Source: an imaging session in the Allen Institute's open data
# VIP interneurons wind up over seconds, in a mouse that steps after moving dots

When a screen full of dots drifted from behind this mouse towards its nose, the animal often took a few steps forward, a quarter of a second later. Nothing rewarded it for doing so. The VIP interneurons of its visual cortex, a cell class known for firing during locomotion, also responded strongly to those dots. It would be natural to conclude that the cells were reporting the steps.

For the most part they were not. They responded well when the mouse stayed still, and a brief burst of steps barely shifted their average activity. What raised them was input that lasted. Their activity climbed for about five seconds into a run. It also climbed from one field of dots to the next, and a single break in the sequence set it back. On top of this slow, widely shared signal, each area had its own preferences for motion, and two areas responded to coherent motion in opposite ways.

## The circuit and the experiment

VIP cells, named for the vasoactive intestinal peptide they make, are inhibitory neurons concentrated in the upper cortical layers. Other work has shown that they chiefly inhibit somatostatin interneurons, which inhibit pyramidal cells. Active VIP cells can therefore release a brake on the cortex. Somatostatin cells inhibit them in return, so the two classes compete. Running recruits VIP cells, whereas large high-contrast patterns favour somatostatin cells, whose responses to them also grow with running (Dipoppa et al., 2018; Millman et al., 2020).

This account rests on one 69-minute Allen Institute OpenScope session in a five-month-old female mouse, head-fixed on a running disc with no task and a single screen to one side. Two-photon calcium imaging followed 108 VIP cell bodies with clear signals, a sample that favours active cells: 32 in primary visual cortex (V1), and 34, 21 and 21 in the posteromedial (PM), lateromedial (LM) and rostrolateral (RL) areas. Of these, 84 lay about 160 µm deep and 24 about 275 µm deep. Activity is given as ΔF/F, the fractional change in fluorescence. A response is the rise from just before a stimulus to its later part.

The mouse first saw small gratings that mapped receptive fields, then two minutes each of full-screen gratings, grey and black. Then came 2,024 one-second displays of moving dots on a dark background, half a second apart. Four in five filled the screen, usually with a small central patch moving in a different direction from the rest. The others showed the patch alone. Coherence, the share of dots moving together, was 60% or 100%, and occasionally zero. The names given to directions assume the institute's usual screen layout.

The four groups of cells looked at different places. Only the V1 cells faced the central patch. The LM cells looked up and forward, the RL cells far forward and somewhat down, and the PM cells down and towards the rear. Any difference between areas could therefore also be a difference between parts of the visual field.

## Steps and runs

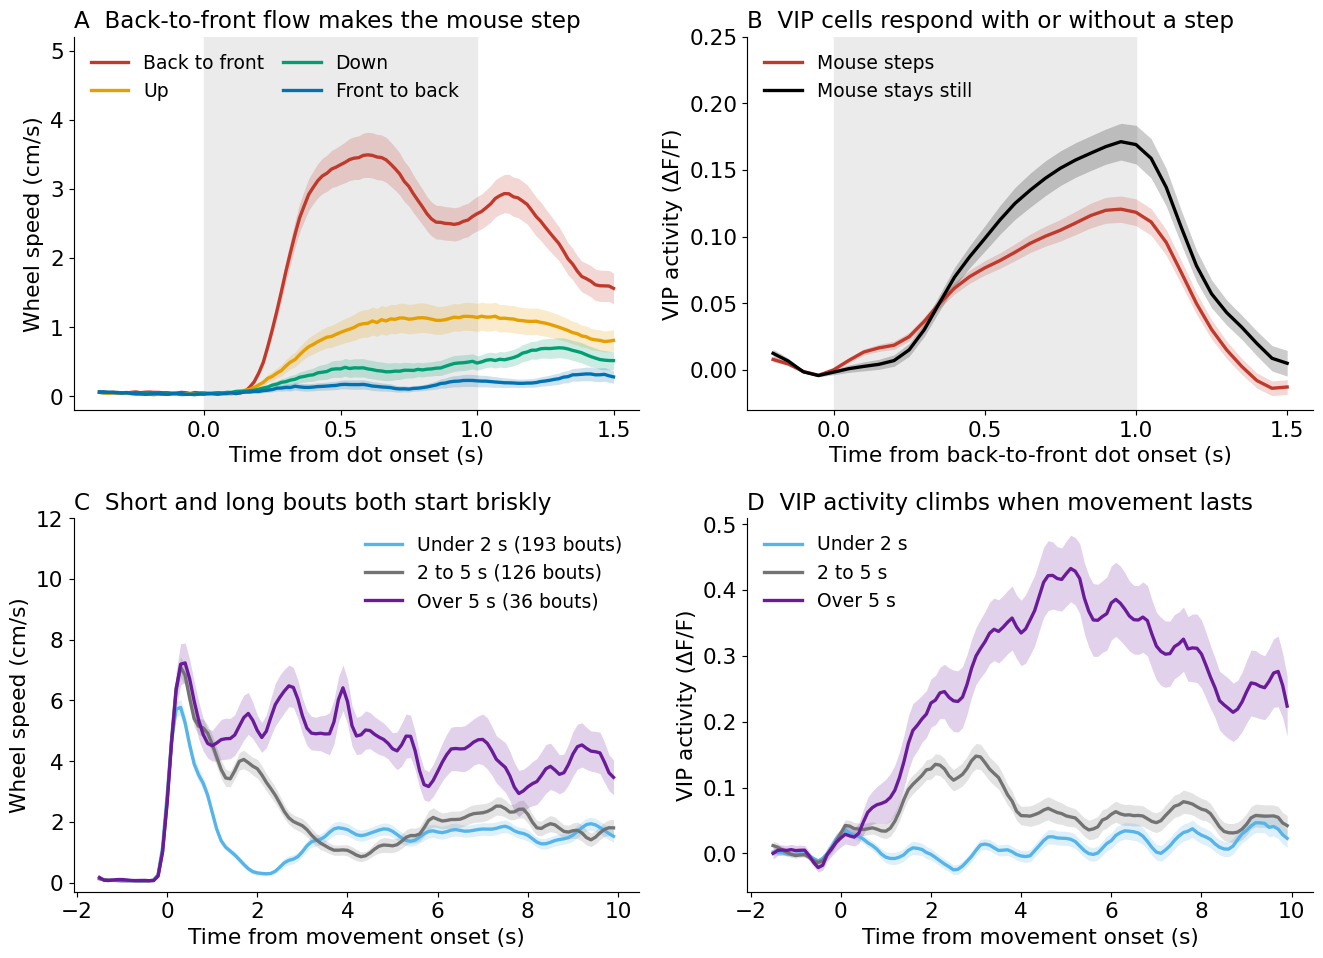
**1. Back-to-front flow triggers stepping, when the animal is ready to move.** Starting from rest, the mouse stepped on 118 of 205 trials of back-to-front flow (58%) and on 10 of 220 trials of front-to-back flow (5%). Upward and downward flow gave 24% and 12% (panel A; bands and error bars in all figures are standard errors). A typical response began after 0.25 s, reached 10 cm/s and covered 6 cm. It needed wide, coherent motion. Incoherent dots drew steps on only 5 of 28 trials, and the patch alone moving back to front on 4 of 26.

The response came and went with the animal's state. It occurred on 55 of 57 opportunities in the first 17 minutes of dots, on 11 of 78 during a quiet quarter of an hour, and on 52 of 70 afterwards. The VIP cells carried direction just as well throughout. Their activity identified which of four directions was shown on 68% of trials in the quiet spell and 69% overall.

This looks like an optomotor reflex. A world sliding forward is what an animal sees when it slips backward, and stepping forward would correct the slip. Since the motion signal in these cells survived when the stepping lapsed, the gate may lie nearer the motor system, or in a subcortical path that bypasses them.

**2. VIP cells follow sustained movement far more than steps.** Back-to-front dots raised the population by 0.14 ΔF/F when the mouse stayed still and by 0.10 when it stepped (panel B). The still trials came mostly from the quiet spell, so this need not mean that stepping suppresses the cells. Across all directions, allowing for period and recent history, a step added about 0.03.

Longer movements brought far more (panels C and D). In 193 bouts shorter than two seconds, the population rose by 0.02 in the first second and showed no net change over three. Individual cells did shift a little, 34 up and 20 down. In 36 bouts longer than five seconds, it reached half its peak after two seconds and peaked at 0.43 after five. The contrast was also present before any dots were shown, when short bouts and the eight long ones began at nearly the same speed, 6.3 and 6.7 cm/s. Sustained running also tripled the response to dots, from 0.09 to 0.29.

The calcium indicator is too fast to explain this climb, because the same cells fell halfway back within a quarter of a second when dots disappeared. A slow modulatory input fits better. Cholinergic axons in cortex are known to stay active through locomotion and long pupil dilations (Reimer et al., 2016). They are a plausible source, though they were not measured here. The cause could also run the other way, with a rise in arousal both prolonging the run and recruiting the cells.

## What the cells see in a field of dots

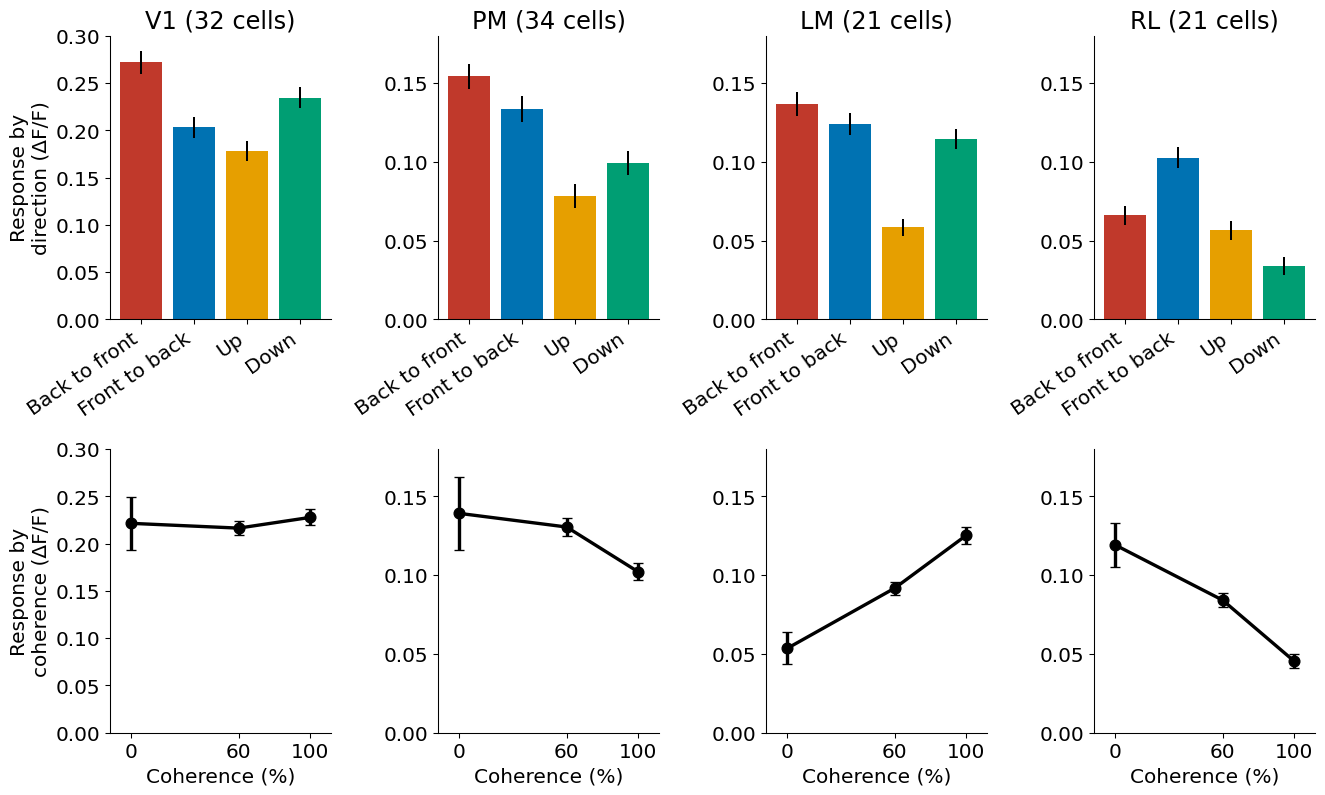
**3. Dots excite nearly every cell, with weak direction biases that differ by area.** Full-field dots raised activity in 102 of 108 cells. The mean response was 0.22 in V1, 0.12 in PM, 0.11 in LM and 0.07 in RL. It reached half its height in 0.3 to 0.4 s and peaked only as the display ended. Some of this may be a response to light, since the dots also brightened a dark screen. These are rises from the brief gaps between displays. Only in V1 did dots lift activity above its level on the earlier black screen, to 0.31 against 0.15.

Brightness cannot explain a preference for direction, and 86 cells had one after allowing for running and pupil size. Upward motion was the weakest stimulus in V1, PM and LM, whether or not the mouse moved, and only four cells in the whole sample preferred it (upper row, which includes trials with movement; V1 has its own scale). Back-to-front flow was the favourite of 13 of 21 tuned cells in V1. PM and LM responded almost equally to the two horizontal directions once running speed was allowed for. In RL, 11 of 18 tuned cells preferred front-to-back flow, although its lead over back-to-front nearly vanished in the quiet spell. Direction accounted for only about 2% of a typical tuned cell's variation from trial to trial.

The V1 bias looks surprising, because with faint gratings virtually all V1 VIP cells prefer front-to-back motion, the flow produced by running forward (Millman et al., 2020). But it concerned the background, while these cells faced the patch. Within the patch they leaned the usual way, with 0.23 for front-to-back against 0.17 for back-to-front when the background moved vertically.

The background bias was also entangled with movement. It emerged only after half a second, later than the steps, and allowing for running speed roughly halved it. It was present in the still mouse, at 0.23 for back-to-front against 0.15 for front-to-back, but even then back-to-front flow drew a faint twitch of the disc on half the trials. It was absent on trials from rest in the first 17 minutes. It could come from visual input beyond the patch or from the urge to step, and does not establish a reversed visual preference.

**4. Coherence raises VIP activity in LM and lowers it in RL.** As coherence rose from 0% to 60% to 100%, the LM response grew from 0.054 to 0.092 to 0.125. The RL response shrank from 0.119 to 0.084 to 0.045. PM declined modestly and V1 was nearly flat (lower row). Between 60% and 100%, 12 LM cells increased their response and 3 reduced it, whereas 2 RL cells increased it and 11 reduced it. Both trends appeared in each half of the dot sequence, although the RL decline between 60% and 100% was smaller when the mouse was still.

The two effects involved different directions. LM cells gained mainly from coherent horizontal flow. RL cells kept their response to front-to-back flow and lost much of their response to the other three directions. Incoherent dots, which contain some of every direction, drove them as well as their best coherent stimulus did.

This is roughly the reverse of what is known for the surrounding cortex, where coherent motion is more effective in dorsal-stream areas, including PM and RL, than in LM, and more effective in the lower visual field (Sit and Goard, 2020). One guess reconciles the two. Where coherent flow drives pyramidal cells hard, those cells recruit somatostatin neurons, which then hold VIP cells down.

## Context in time and space

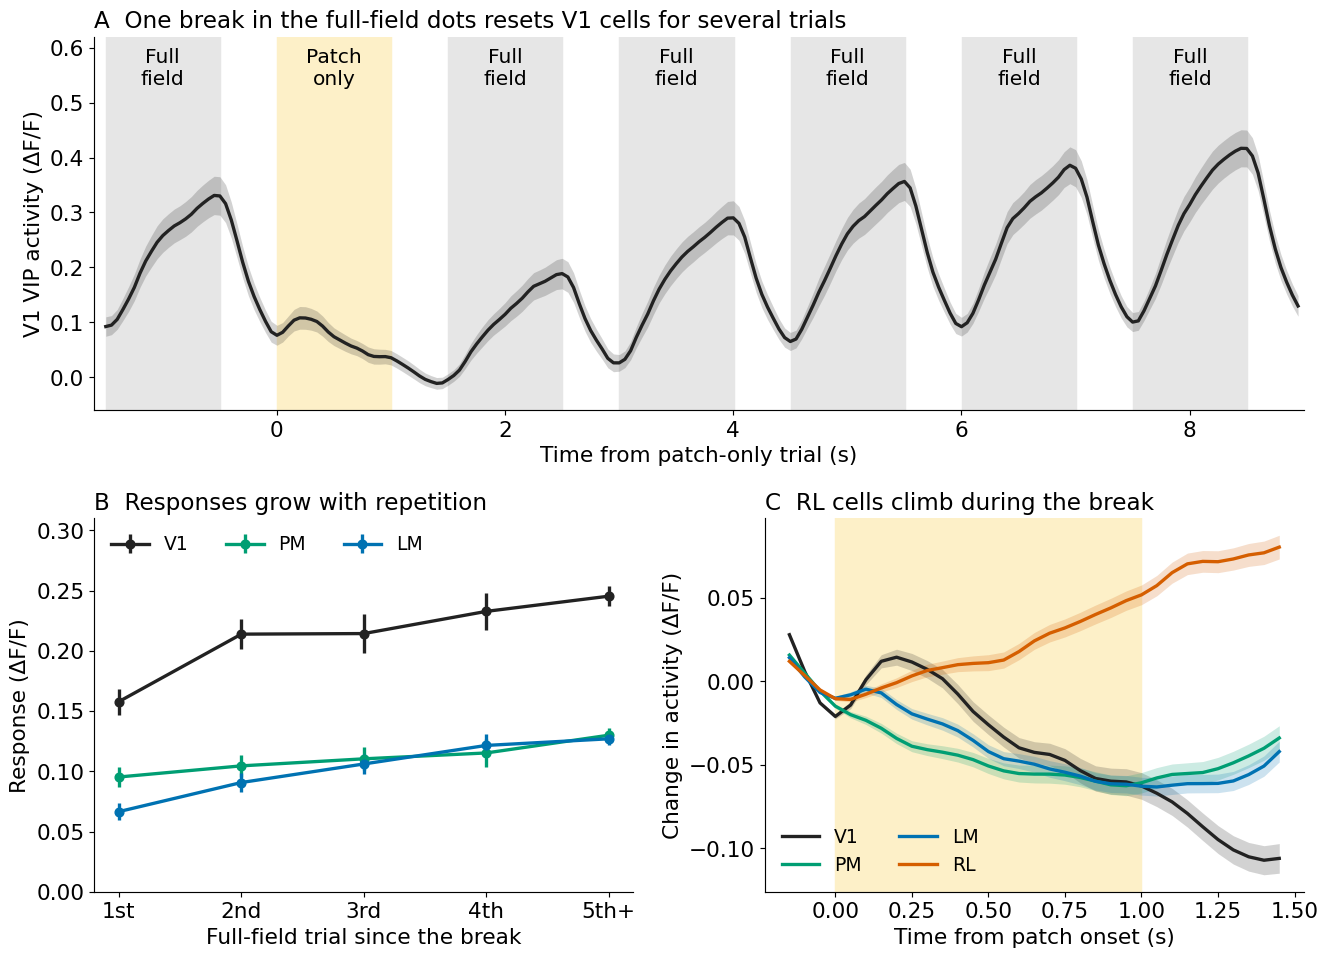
**5. Responses grow with repetition, and one break resets them.** Each patch-only trial left most of the screen dark for two seconds. The next full field evoked a small response, and later ones evoked progressively more (panels A and B). From the first display after a break to the fifth and beyond, the response grew from 0.16 to 0.25 in V1, from 0.07 to 0.13 in LM and from 0.10 to 0.13 in PM. Across these three areas, 52 of 87 cells grew significantly and 5 declined.

The memory lasted several seconds. One break lowered V1 activity during the next four displays by 0.17, 0.09, 0.05 and 0.03, roughly halving every 1.5 s. Leftover calcium does not account for it, because a smaller growth remained after allowing for activity just before each display. The pupil accounts for part of it at most. It was about 40% wider just after a break, but had nearly recovered by the second display, while responses went on growing. Nor did the memory need movement. In the motionless mouse the four V1 deficits were 0.18, 0.08, 0.05 and 0.02, although there the climb after the second display came from a rising level between displays.

VIP cells are known to sensitize over seconds of continuous stimulation, while most somatostatin cells weaken (Heintz et al., 2022). Here sensitization carried across blank gaps and changes of direction. One possible mechanism is that inhibition onto VIP cells fades with use and recovers during the break. Since the break was also a spell of darkness, light adaptation in the retina could contribute.

RL cells behaved differently again. During the break, while the other areas sank, 14 of 21 RL cells ramped upward, against 7 of 87 cells elsewhere (panel C). Their mean rise was about 0.08, as large as their response to dots, and it occurred without movement. When two patch-only trials came in a row the rise doubled, and 15 of 34 PM cells joined in. The patch lay far from the receptive fields in both areas, so for these cells the usual stimulus had simply failed to arrive. VIP cells ramp in a similar way when an expected image is omitted (Najafi et al., 2025). But RL cells were also more active on the black screen than on grey, and this session cannot separate expectation from a slow response to darkness.

**6. V1 cells register a patch that moves against its background.** The patch alone drove V1 cells weakly, by about 0.06 when no full field had just preceded it. Embedded in the full field, its direction influenced 12 of 32 V1 cells and only 2 of the 76 cells elsewhere, as their receptive fields predict. V1 activity identified the patch's direction, out of eight, on 24% of trials, where chance is 12.5%.

V1 responses were also 18% larger when patch and background differed by 90° or more than when they differed by 45° or not at all. The effect held in both halves of the sequence and in the still mouse. It should be treated as tentative, because the dividing angle was chosen after seeing the data, and all mismatched displays taken together did not differ reliably from uniform ones. It would fit a circuit in which uniform motion recruits somatostatin cells most strongly and a local mismatch eases their hold on VIP cells.

## The population as a whole

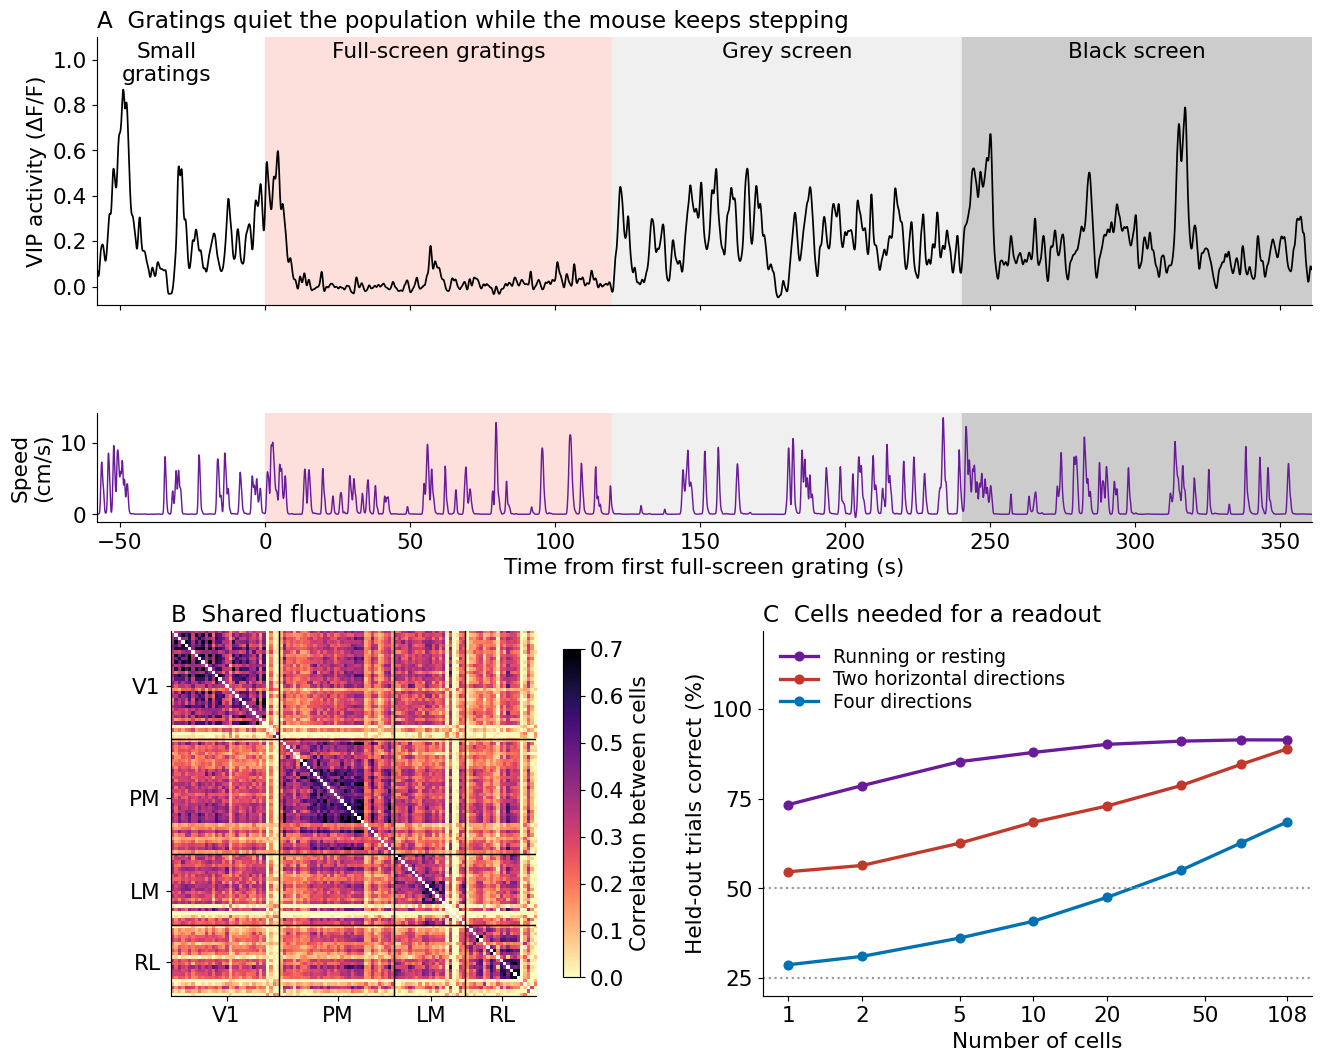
**7. Gratings nearly silence the cells that dots excite.** Full-screen, high-contrast gratings came in the same rhythm as the dots, one second on and half a second off. After their first 12 s, mean activity was 0.01, against 0.21 on the grey screen and 0.18 on the black one (panel A). Of the 108 cells, 104 were less active than on grey. Movement cannot explain this, since the mouse moved 28% of the time during both gratings and grey. Such suppression is well known (Millman et al., 2020). It was not immediate here: through the first five gratings, which coincided with a sustained run, the cells stayed active. Silence set in as that run ended.

When the gratings stopped, the population surged to 0.49 within three seconds, with the mouse standing still. Later peaks on grey were about as high, so this looks like release from inhibition more than a rebound. During full-field dots, by contrast, activity averaged 0.21, the same as on grey. A large stimulus is evidently not enough to shut VIP cells down. Long bars probably recruit somatostatin cells far better than scattered dots do, although the two stimuli also differed in background brightness.

**8. The cells fluctuate together, so a few report running while many are needed for direction.** Across repeats of the same display, pairs of cells were correlated at 0.42 within an area and 0.32 between areas. Allowing for running, pupil size and recent stimuli left 0.32 and 0.20 (panel B). Each area thus formed a loose group inside a wider ensemble. Distance mattered moderately, with correlations of 0.48 for neighbours in the same plane within 75 µm and 0.35 for those more than 300 µm apart.

The deeper cells, which form most of the pale stripes in the panel, were more independent. Their median correlation with upper cells in other areas was 0.13, against 0.26 for the upper cells themselves. They also followed running less closely, at 0.23 against 0.44. The gap persisted among the cells with the cleanest signals. Deeper VIP cells may include a different subtype or receive less of the shared input, but there were only 24 of them.

This organisation sets what another neuron could learn by listening (panel C; dotted lines mark chance). One randomly chosen cell distinguished sustained running from rest on 73% of held-out trials. Five cells reached 85%, and all 108 added little more, at 91%. Telling the two horizontal directions apart took about 70 cells to reach 85%, and accuracy was still rising at 89% with all of them. Among four directions the population scored 69%, and 67% in the motionless mouse, whereas running and eye measurements alone gave 39%.

## What this suggests about the circuit

In this one mouse, VIP activity depended mostly on what had been happening for the last few seconds: whether movement had continued, whether the dots had kept coming, whether gratings filled the screen. The details of visual motion made smaller, local adjustments. The direction, coherence and repetition effects were several times larger in cell bodies than in the surrounding tissue, and they remained when that background was fully subtracted.

If these cells disinhibit pyramidal neurons as they do elsewhere, they would leave cortical gain almost untouched by a brief step and raise it when locomotion or visual flow persists. That consequence is an inference, since neither somatostatin nor pyramidal cells were recorded. The opposite effects of coherence in LM and RL, and the RL ramp during breaks, rest on one site per area in a single animal, and are the results that most need repeating.

